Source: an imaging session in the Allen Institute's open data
# Inhibitory cells in visual cortex keep reporting a pattern that has stopped changing

Inhibitory neurons in mouse visual cortex are often described as generalists that pool their neighbours' activity and care little about what is on the screen. In this mouse, at the first stage of its training, the average inhibitory cell fitted that description. Mean activity rose and fell with small fidgets and was about the same for each of four striped patterns.

Single cells behaved differently. Five seconds after a motionless pattern appeared, two thirds of them still signalled which one it was. Many even separated two patterns whose stripes had the same orientation. Movement, or the arousal that came with it, was the strongest measured influence on how active the population was, while the image shaped which cells carried that activity.

## The circuit and the experiment

Other work divides cortical inhibitory cells into a few families. Parvalbumin (PV) cells inhibit the cell bodies of excitatory neurons, and somatostatin (SST) cells inhibit their dendrites. VIP cells mainly inhibit other inhibitory cells, especially SST cells. Layer 1, at the surface, has its own sparse population, including slow-acting neurogliaform cells. Here all families carried the calcium indicator jGCaMP8s, so any assignment of a cell to a family below is a guess.

The recording covers 468 cell bodies in primary visual cortex of one four-month-old male. They lay in eight planes, 32 to 324 µm deep and 400 µm wide, each imaged about 11 times a second. Activity is given as fluorescence change relative to baseline (% ΔF/F), and differences as percentage points. "Inferred firing" is a rough estimate with the slow decay of the calcium signal removed.

The session was the 15-minute conditioning stage that opens the Allen Institute's change-detection training, in which a stationary full-screen grating turns by 90° and water arrives whatever the mouse does (Garrett et al., 2020, eLife). There were 122 changes, 5.8 to 11.5 s apart, each followed about 0.11 s later by a drop.

The grating took four angles. I call 0° and 180° vertical A and B, and 90° and 270° horizontal A and B, following the usual convention. Vertical and horizontal strictly alternated. The two members of each pair are "twins". A half turn leaves orientation unchanged but can move the light and dark bars, so twins presumably differed in stripe position. The images were not available to confirm this.

The mouse drank promptly after 96 of the first 103 changes, and after only 3 of the last 19. Its first lick came about 0.36 s after the change and did not get faster. It also licked between drops, about once a second on average. It hardly ran. Instead it rocked the wheel back and forth, moving the surface 11.8 m in all while advancing only 0.5 m.

## Two thirds of the cells signal which grating is present

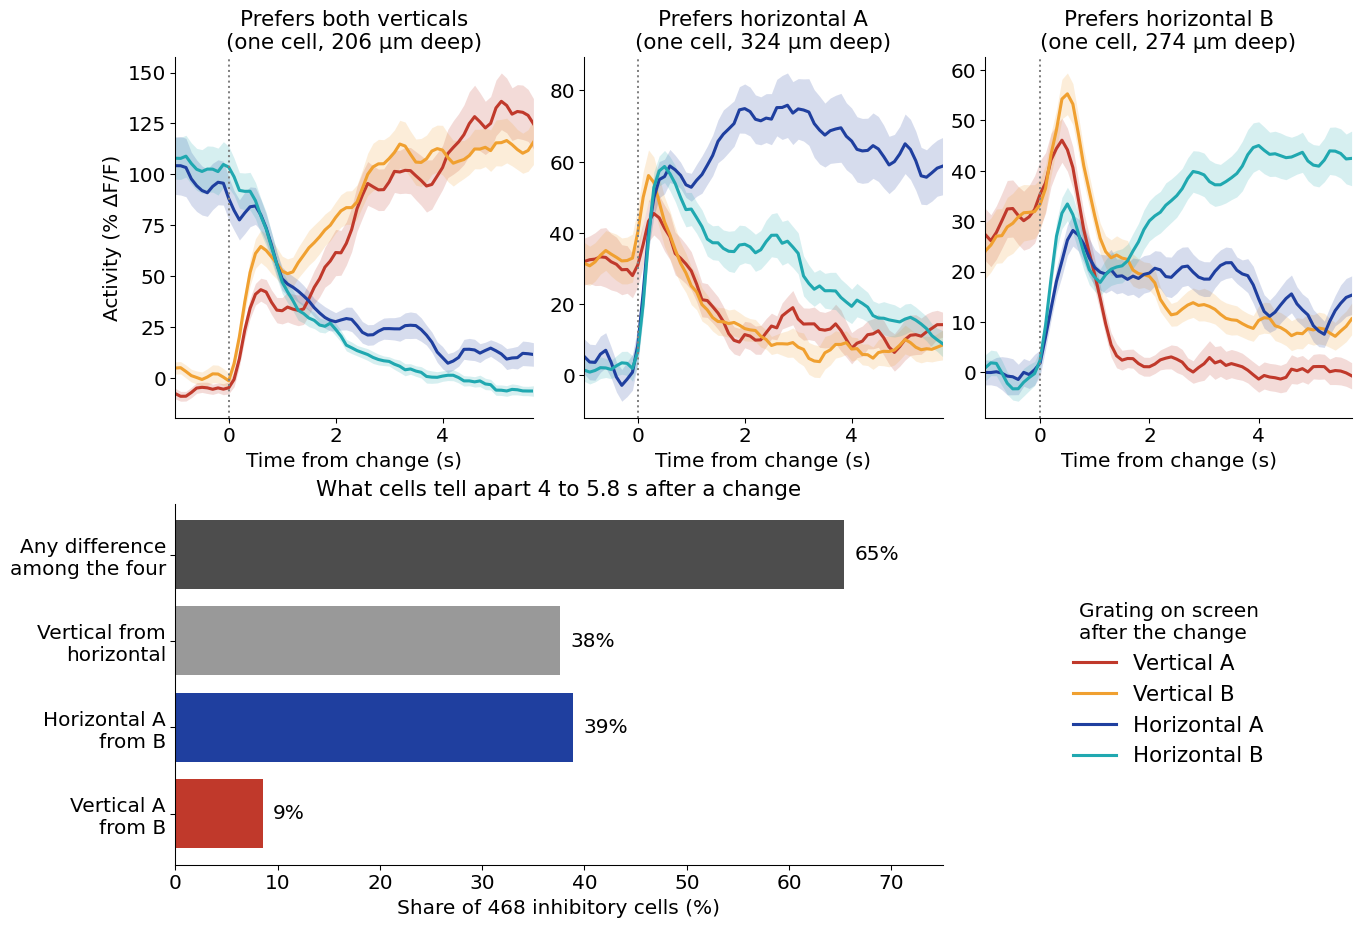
The top row shows three especially clear cells, with shading for the standard error across trials. The bars summarise all cells. Between 4 and 5.8 s after a change, when the drop had usually been consumed, 306 cells (65%) differed reliably among the four gratings. In a typical selective cell, the best and worst gratings were about 21 points apart. Yet the population mean stayed between 16 and 20% for all four, because cells had different favourites.

The pattern across cells identified the grating on 96% of held-out trials, where chance gave 25%. The pattern from the first half of the session still identified 89% of gratings in the second half. Movement was similar under all four gratings, and identification reached 95% during stillness alone.

The surrounding mesh of fibres, the neuropil, also identified the grating well (94%), as might be expected of a mesh made of inhibitory cells' own branches. Its glow is an unlikely source of the cells' preferences, however. These were typically seven times larger in a cell body than in the patch around it, and 93% of selective cells stayed selective after allowing for that patch. Preferences were intermingled: cells within 50 µm sideways of each other shared a favourite 29% of the time, and distant cells 28%.

A plausible mechanism is unequal pooling. PV cells are known to be broadly tuned, but neighbouring PV cells differ, and each connects most strongly with excitatory cells that respond as it does (Znamenskiy et al., 2024, Neuron). A few strong inputs could give an inhibitory cell a stable preference. Four gratings cannot show that the tuning is sharp, only that it is reliable and lasting.

## Horizontal twins are as distinct as different orientations

The two horizontal gratings were told apart by 182 cells (39%), about as many as told vertical from horizontal (176 cells, 38%). Of those 182, 110 had no detectable preference for orientation once the twins were averaged. Sorting trials by orientation alone would have made them look untuned. These cells probably care where light and dark fall within their receptive fields, which would follow if their strongest inputs agreed on that position.

The vertical twins were told apart by only 40 cells (9%), although each pair was shown 61 times. Across the population, the horizontal twins were separated by 0.49 standard deviations of a cell's activity and the vertical twins by 0.28. Gratings of different orientation were separated by 0.42 to 0.46.

My guess is that eye movements cause this asymmetry. Head-fixed mice make mainly horizontal eye movements, of about 12°, when they try to turn their heads (Meyer et al., 2020, Current Biology). That is about half the 25° stripe cycle published for the early training gratings. Such a shift would swap light and dark vertical bars on the retina, but would slide along horizontal bars and change little.

The evidence for this idea is weak. Fidgeting widened the separation of the horizontal twins from 0.37 to 0.61, and that of the vertical twins only from 0.27 to 0.33, but in proportion the two gains did not differ reliably. The vertical signal survived fidgeting, and the whole population still told the vertical twins apart on 93% of trials. Eye position was not available. The way the stripes happened to fall on this patch of the visual map could also explain the asymmetry.

## A change brings a burst, a lull and then a lasting preference

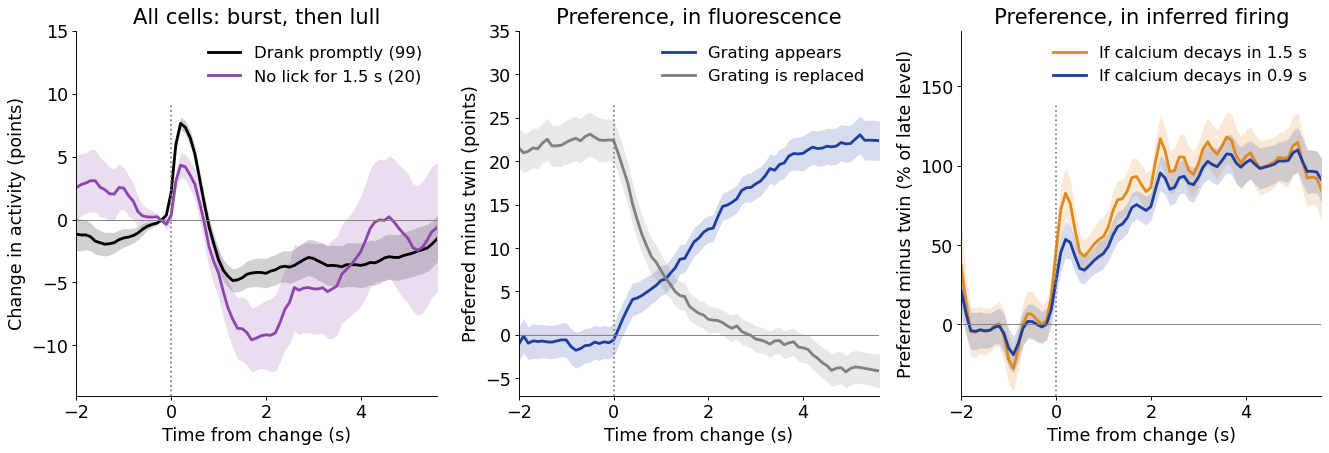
In the first half second after a change, 312 cells (67%) became more active and 33 less. The population rose by 6.7 points on average and peaked at about 0.2 s, before the typical first lick. Then it undershot. Between 1 and 2 s, 282 cells (60%) were below their earlier level. Inferred firing went from 1.8 times its earlier rate during the burst to 47% of it at 0.6 to 1.1 s, and was back to 91% by about 3 s. The lull took firing to roughly its level in a still mouse, whatever came before, so the 33 changes that found the mouse still produced no undershoot.

Drinking was not needed for either phase (left panel). After the 20 changes that drew no lick within 1.5 s, inferred firing also fell to 47%. The burst was smaller on those trials, 3.8 points against 7.1. Most came late in the session, so satiety and elapsed time are confounded. Water was delivered at every change, so a contribution from the valve or the drop cannot be excluded.

The middle panel follows the cells that distinguished the horizontal twins. Their preference kept growing for several seconds under an unchanging image. It took 1.6 s to reach half its final size, but only 0.7 s to lose half when the grating was replaced. On presentations lasting at least 8 s, it measured 25 points at around 5 s and 26 points beyond 7 s.

Calcium building up in steadily firing cells explains only part of that climb, because it would make the rise as quick as the fall. The right panel removes the calcium decay, assuming a time constant of either 0.9 s, matching the fall, or a slower 1.5 s. In inferred firing, the preference appeared within about 0.3 s at half to three quarters of its final size. It sank to 40 to 50% during the lull and approached full size at 2 to 3 s. These cells therefore seem to signal the pattern almost at once, but to reach their lasting preference only as they recover from the lull.

The burst probably reflects a wave of excitation from the new image. The lull could come from depression of those inputs or from slow inhibition triggered by the burst. Small eye movements might then sustain the response by refreshing the retinal image. None of these mechanisms was measured here.

## Fidgets lift almost every cell

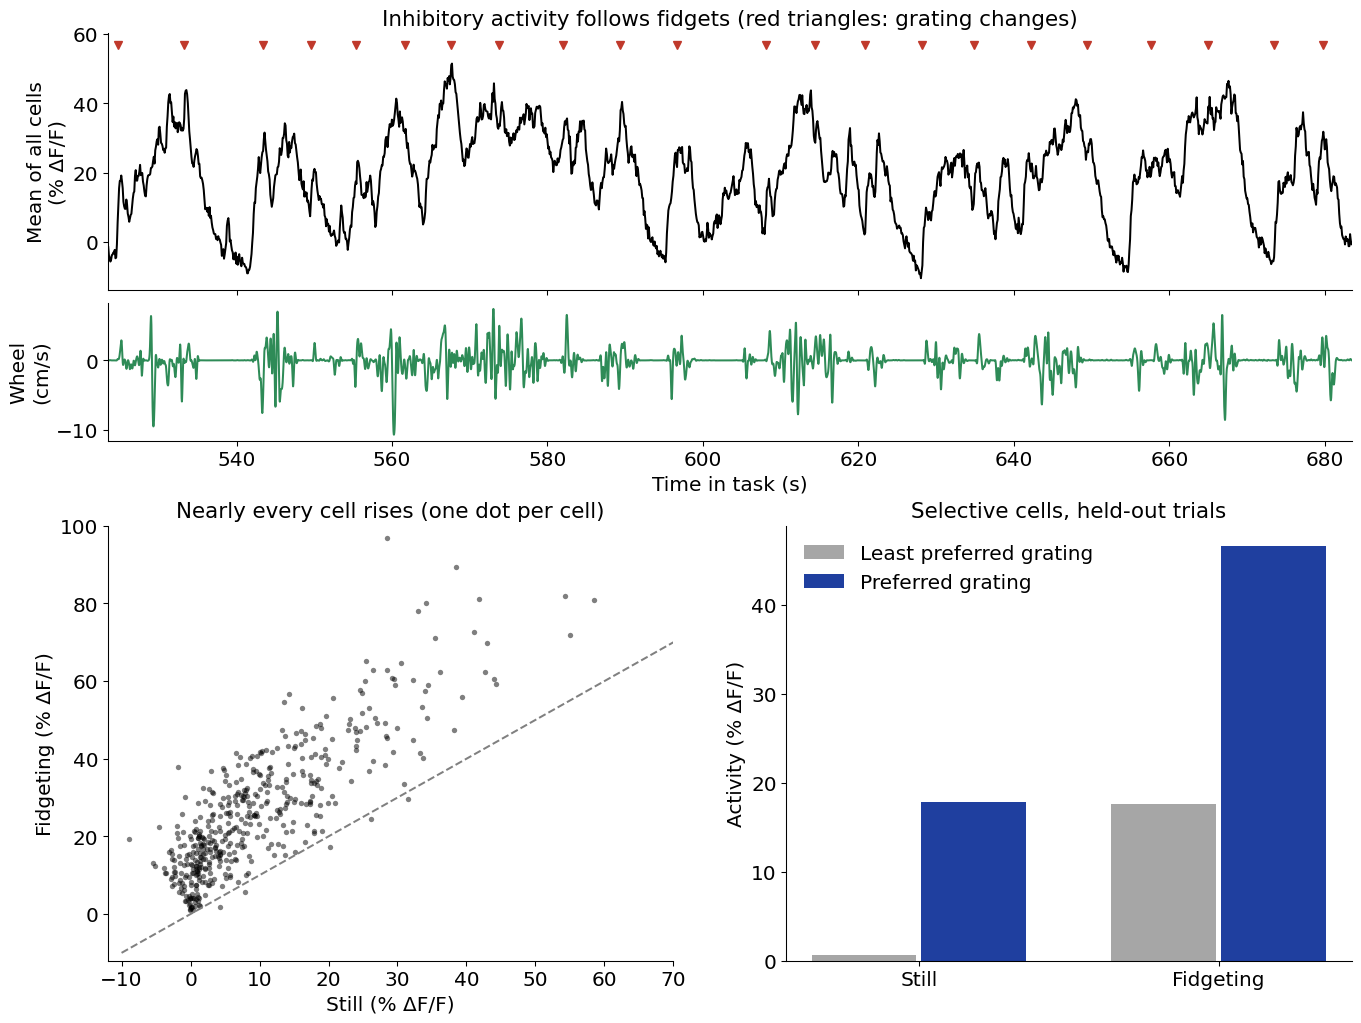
The mouse was fidgeting for 46% of the task, meaning that the wheel averaged more than 1 cm/s in either direction over the preceding second. It was still, below 0.25 cm/s, for 25%. Although a typical fidget was only about 2 cm/s, 445 cells (95%) were reliably more active during fidgets and just one was less active. Two cells lie beyond the axes of the scatter plot.

Mean activity went from 10 to 27%, a rise about two and a half times the size of the burst after a grating change. Most cells gained between 5 and 30 points, and each kept roughly the same sensitivity in both halves of the session (correlation 0.76). Wheel movement predicted about a third of the variance of the population mean in held-out periods. The timing of grating changes predicted about 3%, and licking alone predicted none.

Tissue displacement should brighten some cells and dim others. In uncorrected fluorescence, 433 cells brightened and none reliably dimmed, and cell bodies brightened about twice as much as their surroundings. Movement cannot be separated from arousal here, however. All 22 clear starts from rest that fell between changes also came with at least one lick, so a fidget is best read as the whole animal stirring.

Fidgets also enlarged visual preferences. In held-out trials, the gap between a selective cell's best and worst grating grew from 17 points in stillness to 29 during fidgets. This gain is less secure than the general rise. Allowing for it did not improve moment-to-moment prediction of the cells' activity, and a nonlinear indicator could exaggerate it.

A simple disinhibition scheme, in which movement excites VIP cells and these silence SST cells, predicts a sizeable suppressed population. None appeared. This agrees with reports that running activates VIP, SST and PV cells together during visual stimulation (Pakan et al., 2016, eLife). In this mouse, rocking in place was enough. The likely drive is a mixture of arousal-related neuromodulation and increased local excitation.

## The burst is weak in a band at the top of layer 2/3

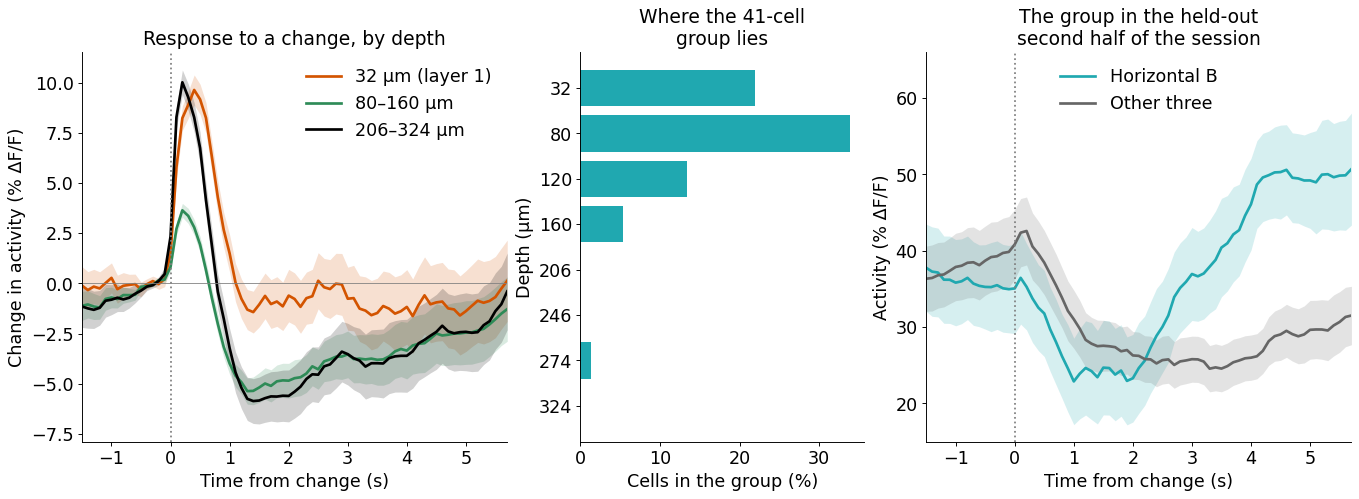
The response to a change did not vary smoothly with depth (left panel). It averaged 8.1 points in the 41 layer 1 cells at 32 µm, only 3.1 in the 179 cells at 80 to 160 µm, and 9.0 in the 248 cells at 206 to 324 µm. The middle band runs from about the lower edge of layer 1 into layer 2/3, and 58% of its cells still had a reliable burst. Lasting grating selectivity followed the same profile, at 80%, 51% and 73% of cells. The weak burst in the middle band persisted among the least noisy cells, and the band responded well to fidgets, gaining about 15 points against 21 above and 18 below.

Layer 1 also had its own timing. It peaked at about 0.4 s, against 0.2 s deeper down, and its mean fluorescence barely undershot. Between 1 and 2 s, 44% of its cells remained above their earlier level, compared with 12% of deeper cells. This rests on a single plane, and slower calcium clearance could contribute.

The profile probably reflects a changing mix of families. VIP cells are common in upper layer 2/3, and PV and SST cells become more prominent below. If the lingering layer 1 cells are neurogliaform cells, their slow inhibition could help produce the lull beneath them. That is a guess based on timing alone.

## A superficial group pauses together and favours one grating

One set of 41 cells stood out because its members fluctuated together beyond what the gratings and measured behaviour explained. Of these, 37 lay at 120 µm or shallower (middle panel above). They were scattered across the whole width of the field, and formed the tight core of a continuum with no sharp boundary.

The group was identified in the first half of the session and held together in the second. There its members correlated at 0.64 on average, against 0.31 among other cells. After stimulus and behaviour were accounted for, the figure was 0.49, against 0.23 among non-members at 80 to 120 µm. A grouping based on the second half contained 57 cells, including 36 of the 41.

These cells gained 25 points during fidgets, against 18 elsewhere and about 22 in similarly bright cells. They almost lacked the burst, and their inferred firing dropped to a quarter of its earlier rate during the lull. From about 2 s onward they recovered mainly under one grating, horizontal B. It was the favourite of 21 of the group's 25 selective cells, against a little over a third of other selective cells. In the second half, their late activity averaged 50% under that grating and 29% under the others (right panel). The evidence is moderate: it comes from 16 presentations of that grating, the gap was only half as large in the first half, and the preference was not reliable in the average of all cells at 80 to 120 µm.

Their depth and suppression suggest that many are VIP cells, which are known to be suppressed by high-contrast gratings (Millman et al., 2020, eLife). Perhaps horizontal B drove the cells that inhibit them least, so that their shared preference is really a shared release. One observation sits badly with the label. Reward activates VIP cells across much of the cortex (Szadai et al., 2022, eLife), yet this group fell quiet just as the mouse drank. Either visual suppression outweighed the reward signal, or these are other cells.

## Cells with the same favourite tend to fluctuate together

Shared activity was widespread. During the task, 92% of cell pairs were positively correlated, with a mean of 0.29, and one common fluctuation carried 34% of the variance. Accounting for gratings, wheel movement and licking left a mean correlation of 0.18, so much of the common drive came from something unmeasured, possibly arousal. Double counting contributed little: only 3 of 76 overlapping pairs in adjacent or simultaneously scanned planes correlated above 0.7.

The remaining correlation depended more on preference than on sideways distance. It was 0.21 between cells with the same favourite grating and 0.13 between cells favouring different orientations. Cells favouring horizontal B supplied much of that excess. Without them, pairs correlated at 0.16 if they shared a favourite and 0.11 if they did not. Across the width of the field, correlation fell only from 0.21 to 0.18.

About 37 s of usable recording before and after the task, when the screen was presumably blank, showed a weaker version of this structure. Cells with the same favourite correlated at 0.15 and other pairs at 0.12, a small difference that exceeded shuffled preferences. The superficial group stayed coherent, at 0.40 against 0.16 among other cells. Before the task began, with no grating and no licking, 90% of cells were already more active during movement.

The resemblance was only partial. The full pattern of pairwise correlations without a grating matched the task pattern at 0.38, whereas equally short excerpts of the task matched it at 0.57 to 0.78. Lasting shared inputs or connections may tie these cells together, with the image adding structure of its own.

## What this session adds

At the start of training, this mouse's inhibitory cells already carried three overlapping signals: a near-universal rise with small movements, a burst and lull at each change, and a lasting report of the particular pattern in view. Nothing here shows that reward created any of them. The burst showed no reliable trend over the session, and grating preferences were largely stable.

The session also shows how easily the third signal could be missed. It all but disappears when cells are averaged together, and much of it disappears when gratings of the same orientation are treated as one stimulus. Whether it gives excitatory cells pattern-specific inhibition remains open, because those cells were not recorded.

